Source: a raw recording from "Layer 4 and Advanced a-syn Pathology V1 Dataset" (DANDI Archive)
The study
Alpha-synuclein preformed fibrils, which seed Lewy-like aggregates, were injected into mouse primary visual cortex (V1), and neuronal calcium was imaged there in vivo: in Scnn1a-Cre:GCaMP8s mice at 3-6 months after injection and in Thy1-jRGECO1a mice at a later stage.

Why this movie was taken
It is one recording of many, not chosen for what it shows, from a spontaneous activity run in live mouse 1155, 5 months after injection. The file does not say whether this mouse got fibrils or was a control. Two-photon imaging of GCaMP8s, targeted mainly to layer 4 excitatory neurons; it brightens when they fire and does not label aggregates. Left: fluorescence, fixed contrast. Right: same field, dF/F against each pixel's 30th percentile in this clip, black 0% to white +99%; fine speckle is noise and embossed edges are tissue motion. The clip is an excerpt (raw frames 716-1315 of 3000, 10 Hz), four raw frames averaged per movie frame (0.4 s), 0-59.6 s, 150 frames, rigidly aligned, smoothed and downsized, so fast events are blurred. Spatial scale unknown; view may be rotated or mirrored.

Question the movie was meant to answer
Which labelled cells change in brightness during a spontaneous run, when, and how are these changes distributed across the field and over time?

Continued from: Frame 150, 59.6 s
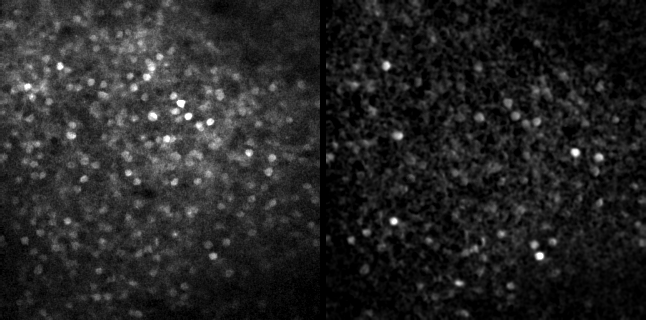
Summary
GCaMP8s reports calcium that enters these mostly layer 4 excitatory neurons when they spike and falls as it is cleared. Spontaneous firing stayed sparse and changed hands throughout. At 0.0 s perhaps a couple of dozen scattered somata were elevated, and at most later times only a handful were strong. Some bouts were brief, probably short bursts. Others lasted: the neuron left of centre was high from 0.0 to 6.4 s and again from 13.2 to 25.6 s, and the low lateral neuron from 7.2 to about 25 s, probably by repeated spiking. Loose local groups joined in around 4.4–5.6, 20.0–20.4 and 41.6–42.4 s, and three neighbours at the upper margin fired together at 34.8 s. Near-silent intervals came at about 28, 30.8 and 47.2 s, and different cells led afterwards. By the end a second lower-lateral neuron, not the earlier one, was strong.

A diffuse signal rose and collapsed repeatedly, notably from 45.2 to 46.4 s. Most regions and somata changed together while the fine pattern of cells was preserved, which favours shared neuropil activity or a common brightness change over abrupt focus shifts. Swings of similar size occur in another run of this mouse and in another mouse. Nothing here can be attributed to alpha-synuclein.

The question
The movie answers this partly. Strong responders are clear: the neuron left of centre (13.2–25.6 s), an upper central neuron (14.4–18.0 s), a clustered central neuron (24.4 s), another upper central neuron (36.4–38.0 s), the upper-margin trio (34.8 s), and flank and lower-lateral neurons (59.6 s). They are scattered through the centre, flanks and lower field, with a recurrently active central cluster. Most onsets are staggered and none is field-wide, but small groups of five or six cells brighten within one 0.4 s step at 2.8, 24.8 and 34.8 s, slightly more than shuffled timing predicts. Opposing changes in nearby cells (20.4–22.0, 57.6–59.2 s) exclude a common gain change as the whole explanation.

Weak cells, diffuse signal and shared troughs remain uncertain. The tissue changes slightly around 24–28, 34–36 and 45–46 s, so weak events there are least reliable. Because each cell is compared with its own 30th percentile, cells active for much of the clip look weaker than they are and appear as dark holes when silent. Spike counts, sub-0.4 s order and connectivity are not resolved.

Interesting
1. Close neighbours sometimes take turns: adjacent flank neurons swap dominance at 29.6–32.0 s, and another flank pair shifts at 57.6–59.2 s. Over the whole clip, though, these pairs are uncorrelated or weakly positively correlated, so the turns are episodes, not a fixed relation. Local inhibition, different inputs or chance could cause them. Test: compare pairwise correlations with time-shuffled data over the full run, then use single-cell optogenetic stimulation.

2. Thin processes brighten with strongly active somata. One returns with its soma's second burst at 24.4 s against a low background, which supports a dendrite invaded by back-propagating spikes. Processes vanish first, but the ceiling hides early decay in most somata; only the one at 42.4–44.0 s shows a modestly faster fall. Confidence is moderate. Test: fast multi-plane imaging with a static structural marker.

3. About ten neurons, including the neuron left of centre and the low lateral neuron, held elevated signals for ten seconds or more while others fired briefly. This could mean sustained input, high intrinsic excitability or abnormal calcium handling. The duration is clear, the mechanism is a guess. Test: targeted electrical recording during imaging, then compare bout durations between fibril-injected and control mice with aggregates stained afterwards.

4. Three upper-margin neighbours jump together at 34.8 s, and two of them strongly again at 45.2 s, both times with a diffuse surge. Shared input during arousal is plausible, but tissue movement accompanies both events. Test: record pupil, running and axial position alongside imaging.

